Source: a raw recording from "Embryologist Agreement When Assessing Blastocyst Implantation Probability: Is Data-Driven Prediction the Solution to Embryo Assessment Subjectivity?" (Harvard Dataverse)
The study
Human IVF embryos were filmed in a time-lapse incubator. The deposit's spreadsheets show that embryologists and a model graded the videos for implantation probability, and that three embryologists also scored embryo morphology. There are no treatment or control groups.

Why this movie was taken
It is one recording of the collection, not chosen for what it shows, and may be uneventful. Its grade and outcome are not given. It shows one living embryo in a round culture microwell (EmbryoScope-type incubator, inferred); the large ring is the well wall. Grey is label-free transmitted light at one focal plane, with no fluorescent marker. No stimulus or treatment is recorded; insemination method and culture conditions are unknown. There are 482 frames, about 15 min apart, from 18.3 h to 138.6 h on the instrument's clock (zero inferred to be insemination); frame 100 = 43.1 h, 200 = 67.9 h, 300 = 93.1 h, 400 = 118.1 h. Earlier hours are not included. Pixel size is unknown. The 716 source frames were resampled to even steps, so an occasional frame repeats; a later stretch with no embryo in view was cut. The compressed video was shrunk to 360 px, with corner labels blanked, fixed contrast and no registration. Abrupt whole-field changes of position, focus or brightness are probably from the instrument or dish handling.

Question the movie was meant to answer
How does this embryo's appearance change over the recording, and when do any visible changes occur?

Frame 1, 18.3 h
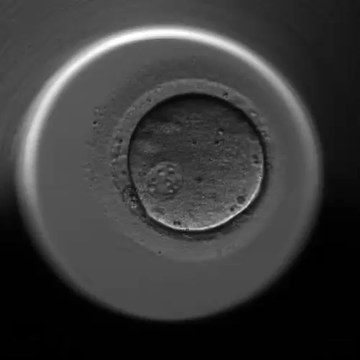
This is a human zygote, a single cell still running on the RNA, proteins and mitochondria that the egg stored. The zona pellucida, a glycoprotein coat, surrounds it and will hold the daughter cells together. Normally the maternal and paternal genomes each form a pronucleus, replicate their DNA and meet. The envelopes then break down and the first cleavage follows at about a day. Later divisions split the cytoplasm without growth, the embryo's own genome takes over around the four- to eight-cell stage, and the cells compact and form a blastocyst by about day five. The recording perturbs nothing; it asks whether and when this embryo passes those steps.

At 18.3 h the cell is undivided and in the pronuclear stage. One pronucleus is clear, lying off-centre near the cortex, with several nucleolar precursor bodies scattered inside, so its envelope is intact. A second is not resolved; it may overlap or lie outside this focal plane, so normal two-pronuclear fertilization cannot be confirmed. Granular material in the narrow perivitelline space beside that pronucleus is probably polar body, perhaps fragmented; if so, this pronucleus might be the maternal one. Small dark inclusions dot the cytoplasm, and granular material clinging outside the zona is probably cumulus-corona residue.

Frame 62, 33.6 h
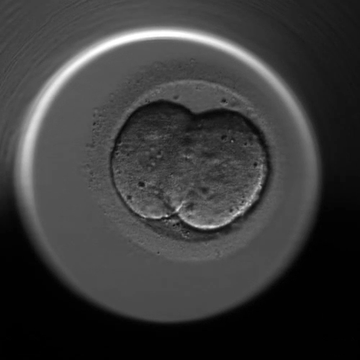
The zygote has completed its first mitosis and is now a two-cell embryo. From about 19.3 h the single pronuclear outline lengthens, and by 21.8 h two overlapping pronuclei are resolved, each with several nucleolar precursor bodies. The second was therefore probably overlapping the first at 18.3 h, and normal two-pronuclear fertilization now looks likely. The pair moved from near the cortex toward the centre, probably drawn by dynein along sperm-centrosome microtubules. Several of the bodies line up along the border between the pronuclei. In other human zygotes, chromatin gathers at this interface, helping the spindle capture both parental genomes.

Both pronuclei disappeared between 26.6 and 26.8 h, indicating envelope breakdown and entry into mitosis. Cytokinesis followed about two hours later, between 28.6 and 28.8 h, presumably through actomyosin constriction, splitting the cytoplasm into two cells of roughly similar size without obvious large fragments. The new cells then roll against each other, and by 33.6 h they lie side by side, with the granular, probable polar-body material by their cleft. Faint clustered spots in one cell suggest a reformed interphase nucleus; the other cell's nucleus is not clear in this focal plane.

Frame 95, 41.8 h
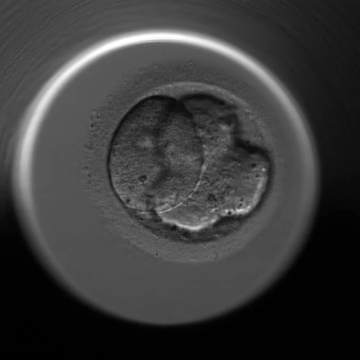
The embryo has ended its two-cell interphase, and one blastomere has entered its second cleavage ahead of its sister. The spots seen in the sister at 33.6 h persist, strengthening the case for an interphase nucleus with nucleolar precursors. They come to lie beside a pale cytoplasmic patch, remain discernible until 41.1 h and are gone by 41.3 h, so its envelope has probably just broken down, although a small focus shift could also hide them. Meanwhile the other blastomere becomes rounder and its outline sharper, consistent with rising cortical tension before division.

That rounded cell is still smooth at 41.6 h and changes abruptly by 41.8 h: deep indentations cut its cortex into lobes, probably as an actomyosin ring constricts between separating chromosomes. Its margin is ruffled and has a further shallow indentation, so transient cortical blebbing, fragmentation or a division into more than two cells all remain possible. The sister is elongated but unfurrowed. Such asynchrony is common in human embryos. The roughly 13 h since first cleavage is within the range of other embryos that reach blastocyst, which average about 10 h with wide spread (PMC4074839).

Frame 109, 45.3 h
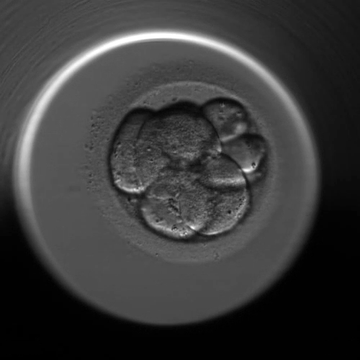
The embryo has passed from two cells to more than four without a clean four-cell stage, because at least one blastomere divided abnormally. By 42.3 h the lobes of the first blastomere have become three rounded bodies meeting at one point, while its sister remains whole. This favours direct cleavage into three over the transient blebbing considered earlier. A tripolar spindle is a likely cause and would missegregate chromosomes, but no spindle or chromatin is visible, and one body could be a large anucleate fragment.

The sister follows about an hour later: its cortex is ruffled and lobed at 43.1 h, and by 43.6 h it has split into at least two cells. Between 44.1 and 44.8 h, one of the first three bodies appears to give rise to smaller rounded ones, too soon for a normal cell cycle, so fragmentation or late cytokinesis is more probable. By 45.3 h rearrangement slows, leaving roughly six to eight unequal, overlapping bodies. In other human embryos, such direct cleavage often accompanies aneuploidy and reduced blastocyst formation.

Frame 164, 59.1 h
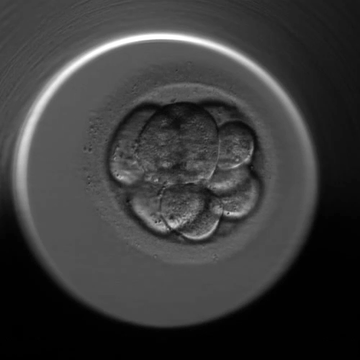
The embryo spends most of this interval in interphase and then begins another round of cleavage. From 45.3 to 52.3 h the larger blastomeres keep their outlines and only settle against each other, as expected while they replicate DNA and, as known from other human embryos, start the major activation of their own genome. One small peripheral body loses its distinct outline by 54.6 h, but its fate is unclear: it may have been hidden, moved out of focus or been resorbed. Its neighbour is rounded, and at 54.6–56.8 h holds clustered spots that may be nucleolar precursors; if so, it is a small blastomere, not an anucleate fragment.

A large blastomere on the lower side starts to indent at 58.8 h, and by 59.1 h it is replaced by at least two smaller cells with a tiny body, probably a fragment, at their junction. It lies where the first blastomere's products settled, so it probably divides about 17 h after they formed, long enough for a full cycle and a new mitosis. The large upper cell shows opposed dark marks and a faint midline, perhaps an early furrow or overlapping cells. No compaction is visible.

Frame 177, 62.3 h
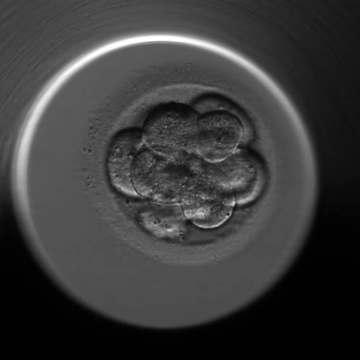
The embryo continues its asynchronous third round of cleavage, as another large blastomere divides and the daughters repack. The upper cell's opposed dark marks and midline were probably an early furrow: between 59.1 and 59.3 h its single broad outline gives way to smaller rounded cells, which converge on a central cleft. That is roughly 16 h after the sister blastomere's division at about 43.3 h, a plausible full cycle. Overlap prevents tracing every daughter or telling a two-way from a multipolar split.

The small neighbour that may contain nucleolar precursors becomes ruffled at 59.6 h and appears pinched into two lobes at 60.1 h, but has a mostly single rounded outline by 60.8 h. It may have begun a cleavage that failed, blebbed transiently, or formed daughters that now overlap. From 60.8 h changes slow until, between 62.1 and 62.3 h, the lower cells shift and one suddenly has a ragged margin. Its neighbours stay sharp, so a focus change of the whole embryo is unlikely. Cortical blebbing around a division or local movement could explain it. About eight to ten unequal bodies remain, with distinct boundaries and no compaction.

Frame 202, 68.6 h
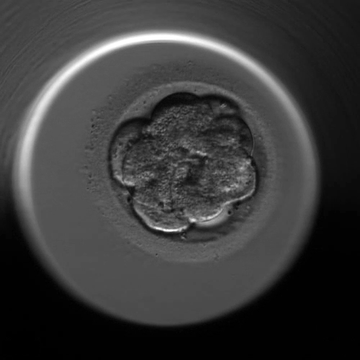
The embryo pauses cleavage and its blastomeres begin to adhere more closely, probably the first stage of compaction. At 63.3–64.3 h most cells are still rounded bodies with complete outlines. From 65.3 h the inner outlines fade as neighbours flatten together, notches between cells become shallower, and by 68.6 h the cell on the side opposite the left-hand blastomere has drawn inward, widening the space beneath the zona there. In other human embryos, actomyosin tension at the outer cortex drives this change while E-cadherin contacts hold cells together. Cell overlap could also hide boundaries, but the shrinking outline favours real tightening. The margin remains lobed, so compaction is incomplete and could reverse at the next divisions.

The lower cell that was ragged at 62.3 h still is at 62.6 h but has a smooth, separate outline by 62.8 h. Such brief ruffling fits cortical blebbing, with or without a division; overlap hides whether it made a daughter. The small cell suspected of failed cleavage shows no clear division and flattens into the group, while tiny fragments stay outside. No further division is visible.

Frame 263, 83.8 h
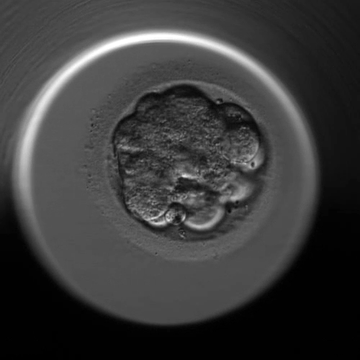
The embryo reverses its early tightening to divide again, then compacts more strongly but leaves some cells out. Adhesion holds through 71.1 h. By 73.6 h several curved cell outlines return and the cell at the upper right bulges out, consistent with rounding as cells enter a fourth round of cleavage. More, smaller bodies appear from 76.3 h, and by 81.3 h the embryo is a loose cluster of roughly a dozen or more unequal cells, though overlap prevents an exact count or tracing of individual divisions.

Between 81.3 and 83.8 h most inner boundaries fade into one granular mass, probably as E-cadherin contacts expand and cortical tension pulls cells together. Several rounded cells on the right and lower sides keep their outlines, as does a small body with dark contents, perhaps a fragment or a dying cell. Compaction is therefore partial. In other human embryos, excluded cells are often aneuploid or products of abnormal cleavage; these might descend from the earlier direct cleavage, but their lineage is not traceable.

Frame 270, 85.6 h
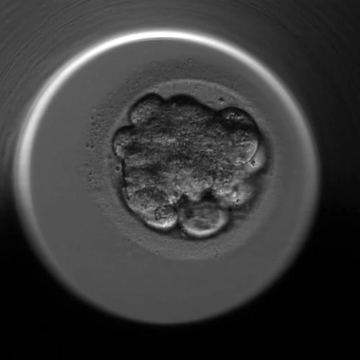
The embryo keeps pulling its core together, but more cells at its edge separate from it, so compaction remains partial. The upper margin draws inward, mostly between 84.1 and 84.8 h, widening the space beneath the zona, while inner boundaries stay blurred, consistent with cortical tension and spreading contacts. Over the same period two cells on the upper-left side, which were almost flush with the mass at 83.8 h, bulge out with deeper notches. The exclusion noted on the right and lower sides therefore extends further. Weaker adhesion or sorting out by a more contractile core could explain this; rounding before mitosis is also possible, but no furrow is visible.

The rounded cell at the bottom becomes more distinct across a cleft. The small body with dark contents shifts from the notch beside it until, by 84.8 h, it lies within the outline of the neighbouring lower-left cell and remains there. It may be lying over that cell or being engulfed by it; one focal plane cannot tell. Changes slow after 84.8 h.

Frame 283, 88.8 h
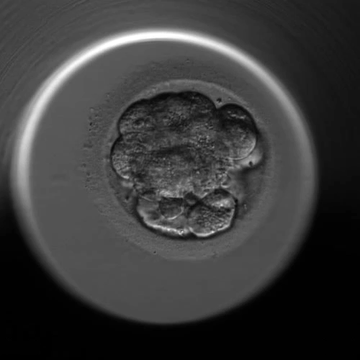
The embryo is sorting into a cohesive main mass and a small excluded group, so compaction is still partial. Between 86.6 and 87.3 h, the lower-left cell, previously continuous with the mass, becomes separated by a distinct boundary and a deepening notch at the left margin. It then closes the cleft with the rounded bottom cell, and by 88.3–88.8 h the two form a cap against the mass. Core contraction with weaker adhesion to these cells could explain this, although the abrupt step and the bottom cell's sharper granular texture suggest some rolling or a focus change too.

Meanwhile the two upper-left cells flatten back into the mass and their notches become shallower, which favours temporary loosening over lasting exclusion there. The mass still has a lobed edge.

The body inside the lower-left cell's outline now has a clear, rounded border. Engulfment, a vacuole or an overlapping small cell all remain possible. By 88.8 h an oblique line crosses the bottom cell, perhaps a late division or a second cell overlapping it.

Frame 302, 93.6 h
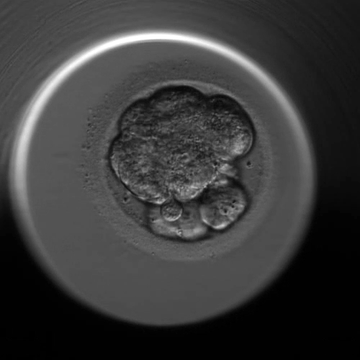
The embryo is consolidating into a morula while two larger cells remain outside it, so partial compaction is becoming more settled. Between 90.3 and 92.8 h the right-hand lobe blends into the main mass. Its inner border fades and the notch above it becomes shallower, while the lower-left margin fills out and smooths by 93.6 h. Expanding adhesion and cortical tension probably drive this, though the cluster also appears to turn slightly, which changes what is in focus. The upper margin now nears the zona; no blastocoel is visible.

The oblique line across the bottom cell fades by 91.3 h, leaving one rounded outline with dark inclusions, so overlap is now likelier than late division. This cell moves up the right side and separates from the mass by a deeper cleft, where small bodies persist. Its paler neighbour remains outside too. The small round body beside the mass has granular contents, favouring a fragment or small cell over a fluid vacuole; engulfment remains unresolved.

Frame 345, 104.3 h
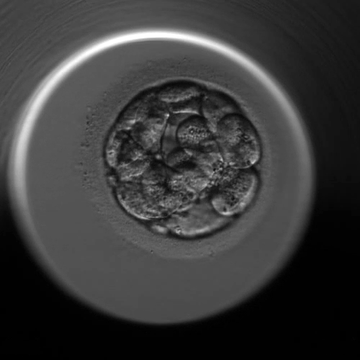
The embryo has probably begun cavitation, the step from morula to blastocyst, though its excluded cells still lie outside the main mass. The mass stays cohesive through 97.1 h. By 98.8 h two pale, rounded bodies bulge from its upper edge, perhaps small cells or blebs, and flatten away again by about 101 h. A boundary also separates the right-hand lobe, so that lobe's blending at 93.6 h was temporary.

From 100.8 h clefts radiate from a central point, and by 102.6 h they widen and many smaller cells become distinct. By 104.3 h thin, taut borders enclose a clear space, while the outer cells smooth out against the zona. In mouse embryos, Na⁺/K⁺-ATPase-driven ion transport draws water in behind tight junctions, opening small lumens that merge. Decompaction during divisions could also open gaps, but the clear, stretched space favours fluid accumulation.

The cell with dark inclusions remains rounded outside the mass, and its paler neighbour spreads along the zona. The small round body stays distinct until about 98.6 h and is then squeezed between the mass and the zona, where small pale bodies remain at 104.3 h, so it probably persists outside the epithelium. Trophectoderm and inner cell mass cannot yet be distinguished.

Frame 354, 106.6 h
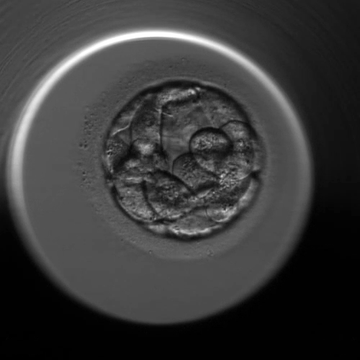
The embryo is now steadily enlarging its blastocoel, which makes cavitation much likelier than the decompaction considered at 104.3 h. The clear space widens in nearly every frame, mainly toward the right and downward, while its bordering cells stay joined instead of separating. Continued ion transport and water entry behind tight junctions probably inflate it. By 106.3–106.6 h the upper-right partition is faint and the space reaches nearer the outer wall, perhaps because that cell is stretching or lumens are merging.

The rounded granular cell beside the cavity shifts toward the right side, and a second rounded cell is exposed on the cavity floor. They could belong to a future inner cell mass, but position alone cannot establish this.

Because the zona shows no clear expansion, the growing mass takes up the remaining space: the excluded cell with dark inclusions flattens against the zona, and its paler neighbour thins to a crescent. Both still appear outside the mass.

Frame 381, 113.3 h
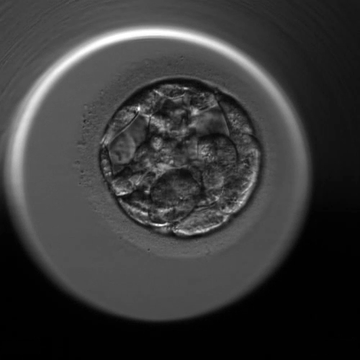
The embryo loses its blastocoel and then pumps it back up. The cavity keeps enlarging to its widest at 108.3 h, but by 108.6 h, one frame later, the main mass has drawn inward as a lobed cluster with only a dark remnant of the space, leaving a wide gap beneath the zona. By 108.8 h it looks solid. Emptying within about 15 minutes fits fluid escaping through a breached seal, perhaps where junctions failed under pressure or around a dividing outer cell, with cortical contraction helping; the leak itself is not visible.

Refilling is much slower. Small spaces return by 109.8 h, a central cavity opens by 111.1 h, and by 113.3 h the embryo again fills the zona, with clear spaces on the left and upper right. Resealed junctions and continued ion transport probably drive this recovery. Turning or focus shift may explain why granular cells now cover the centre.

Collapse also shows that the cell with dark inclusions and its paler neighbour are separate from the mass, and a third rounded cell on the right also appears excluded. A small round body is exposed beside them. Re-expansion flattens the three cells against the zona. An inner cell mass remains unresolved.

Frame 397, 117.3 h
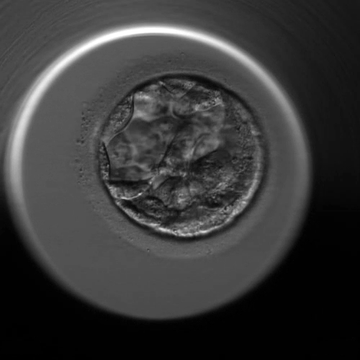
The embryo continues to refill after its collapse, and its separate fluid pockets are enlarging and probably joining into one blastocoel. The left-hand lumen rounds up and widens by 114.6 h. Notches remain between the excluded cells on the right and lower sides at that point, but they are largely closed by 115.3 h. By 116.1 h thin, taut partitions divide several clear spaces across the upper half. By 117.3 h the left and upper spaces look nearly continuous, and granular cells are confined mainly to the lower and right sides. Sustained ion transport behind resealed junctions probably drives this; partitions leaving focus could exaggerate the merging.

Pressure now appears to shape the cells. Those on the left rim thin into narrow bands, as trophectoderm would, though one upper-left cell still bulges inward. The excluded cells flatten into a granular layer against the zona, which hides their boundaries without showing that they have joined the epithelium. The embryo's outline grows slightly, perhaps the first stretching of the zona. The lower granular cells could include inner cell mass, but no compact cluster is resolved.

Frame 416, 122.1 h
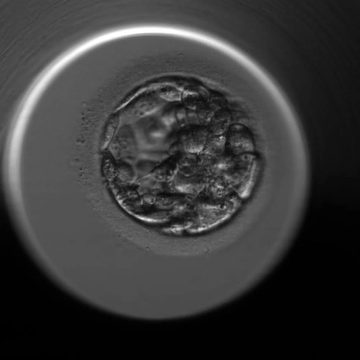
The embryo is now cycling between collapse and refilling, so its outer epithelium can pump fluid but does not hold pressure for long. Small notches open on the right and lower sides by 118.1 h, and between 118.3 and 118.6 h the mass abruptly contracts and its clear space shrinks. It refills the zona by 120.6 h and is still full at 120.8 h. By 121.1 h it has drawn in again, especially on the right, and it is reinflating from the left by 122.1 h. Each contraction takes no more than about 15 minutes, whereas the completed recovery takes about two hours. That is faster than the first one, probably because collapse is only partial and a lumen persists on the left. Junctions failing under pressure or around dividing cells could explain the leaks, with cortical contraction helping.

At 120.6 h a thick oblique cellular partition still separates two spaces, so the merging suggested at 117.3 h was incomplete or overstated. Each collapse exposes several rounded or flattened cells on the right and lower sides, confirming that they remain outside the epithelium. The refilled embryo grows no larger, and an inner cell mass is still unresolved.

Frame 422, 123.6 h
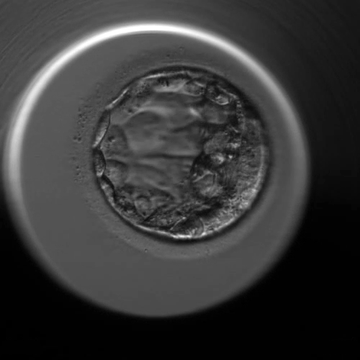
The embryo rapidly reinflates and, for the first time, clearly stretches its zona, so its outer epithelium is now holding enough pressure to expand. The notches on the right close by 122.6 h. The embryo's outline then keeps growing through 123.6 h, to roughly a tenth wider than at 122.1 h, while the zona thins at its lower side. Sustained ion pumping and water entry behind resealed junctions probably drive this; the seal could still fail again.

The blastocoel spreads rightward, and the upper partition thins by 122.8 h and fades by 123.6 h, as does a fine oblique strand across the lower cavity. One main cavity is therefore likely, although focus may hide remaining walls. Left-rim cells stay thin, consistent with stretched trophectoderm, and faint lines across the cavity may be their out-of-focus borders.

Granular cells are pressed to the right, where a rounded cluster projects into the cavity by 123.6 h, a candidate inner cell mass. The excluded cells outside it flatten against the zona and complicate that identification.

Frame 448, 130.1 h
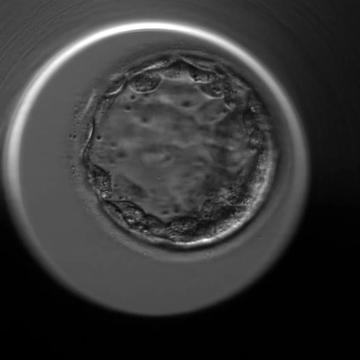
The embryo keeps inflating with only one brief, partial contraction, so its trophectoderm now holds most of its pressure for hours and this is an expanded blastocyst. Its outline grows by roughly another tenth from 123.6 to 130.1 h, and the zona appears thinner. Continued ion and water transport behind sealed junctions probably drives this. At 129.3 h the right-hand wall suddenly pulls away from the zona and its cells round up inside; it is nearly pressed back by 129.6 h. A small, quickly resealed leak or a local contraction could explain this. The cavity lines resolve into a polygonal network at 125.8–126.8 h, which supports trophectoderm cell borders over internal partitions and suggests one main blastocoel.

The rounded cluster on the right sheds or exposes several small round bodies at 125.3–126.8 h, perhaps fragments or dying cells, then recedes and flattens by 127.8 h. Rounded cells reappear there during the 129.3 h contraction, but by 130.1 h only thin cells and a granular lower-right crescent remain. The candidate inner cell mass is therefore unconfirmed: it may be flattened, out of focus or very small, and the crescent may partly be excluded cells.

Rounded cells bulge inward along the upper rim, perhaps preparing to divide or less stretched. At 130.1 h the upper-left epithelium is wavy and separated from a thin outer line, possibly zona, as if not yet fully restretched. Hatching is not shown.

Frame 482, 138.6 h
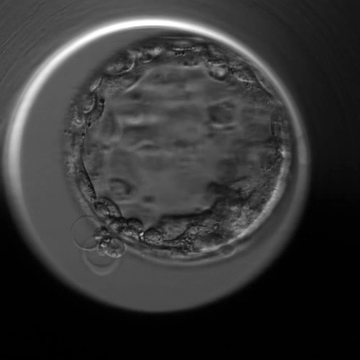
The blastocyst expands further and begins to hatch, with cellular material pushing out through a small gap in the zona. Its outline stays nearly constant through about 132.8 h, then widens by about 15% by 137.1 h and levels off. Continued ion and water transport probably raised the pressure that stretches both trophectoderm and zona.

At 131.1–131.6 h a narrow straight track crosses the lower-left zona, with granules just outside it at first. Granules show there again at 133.8 h, so the gap probably exists hours before larger material passes. A tiny bud follows by 136.1 h. At 136.3 h a thin-walled clear vesicle and a small granular body emerge and swell within one frame; a second vesicle follows by 136.8 h, and by 138.6 h more bodies lie outside, with rounded cells crowded inside the opening. The vesicles are probably fluid-filled trophectoderm blebs or swollen cells. A needle track is possible: in other human blastocysts made by sperm injection, some cells herniate through a small zona slit (PMC8933899), but the insemination method here is unknown. Zona-lysing proteases may also help. The cavity stays open, so the herniation has not emptied it.

From 131.6 h a broad granular mass persists at the lower right, strengthening the inner cell mass candidate I left unconfirmed, though excluded cells could contribute.

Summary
The embryo divides stored egg cytoplasm inside the zona pellucida, joins its cells by adhesion and cortical tension, then probably pumps ions so that water inflates a blastocoel. Two pronuclei were resolved by 21.8 h and vanished at 26.6–26.8 h; two cells were present by 28.8 h. The second cleavage was abnormal: one blastomere became three bodies by 42.3 h, and its sister divided by about 43.3 h. Further asynchronous cleavages came at about 59 h and 73–81 h. Cells tightened by 68.6 h, loosened by 73.6 h, then compacted partially from 83.8 h, leaving several cells outside the main mass. Cavitation probably began at 102.6–104.3 h. The blastocoel collapsed between 108.3 and 108.6 h, refilled by 113.3 h and partially collapsed again by 118.6 and 121.1 h. From 122.6 h, inflation interrupted only by a brief partial contraction at 129.3 h stretched the trophectoderm and zona. Granules appeared at a narrow track through the zona from 131.1 h, and vesicles protruded there from 136.3 h, consistent with early hatching. An inner cell mass remains only a candidate.

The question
This movie answers the question clearly for the main sequence and partly for its details. The embryo changes from a zygote (18.3 h) to two cells (28.8 h), an irregular multicellular cluster (43.3–62.3 h), a partially compacted morula (83.8–93.6 h), a cavitating embryo (104.3 h), an expanded blastocyst (123.6–130.1 h) and a probably hatching one (136.3–138.6 h). Its progress is not steady: compaction reverses by 73.6 h, and collapses interrupt expansion by 108.6, 118.6 and 121.1 h, with a slight one at 129.3 h. Single-plane imaging leaves exact cell numbers, lineages, chromosome content, the start of cavitation and the inner cell mass uncertain. Implantation potential cannot be judged from this movie alone.

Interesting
First, an embryo with apparent direct cleavage (42.3 h) still formed an expanded blastocyst, while cells remained outside its epithelium. Exclusion might remove chromosomally abnormal descendants. In a series of 835 blastocysts, those with abnormal early cleavage all passed through a partially compacted morula, and self-correction was proposed (PMC10772106). I am fairly sure of both events here, but their link in this embryo is a guess. Lineage tracking with live chromatin imaging, and separate sequencing of excluded cells and trophectoderm, would test it.

Second, the blastocoel emptied within one 15-minute frame each time, refilled over hours, then held most of its pressure from 122.6 h. Tight junctions may have matured, or fewer outer-cell divisions may have broken the seal. The size changes are clear; their cause is not. Frequent three-dimensional imaging with a junction reporter and a fluorescent dextran leak assay could separate these.

Third, granules and then clear vesicles emerged at a narrow zona track, with rounded cells crowded inside, while the cavity stayed open. Local herniation of trophectoderm, perhaps through an old injection track, swollen dying cells or escaping excluded cells could explain this. Protrusion is likely; its source is uncertain. Focal stacks, membrane and viability dyes and insemination or biopsy records would help.

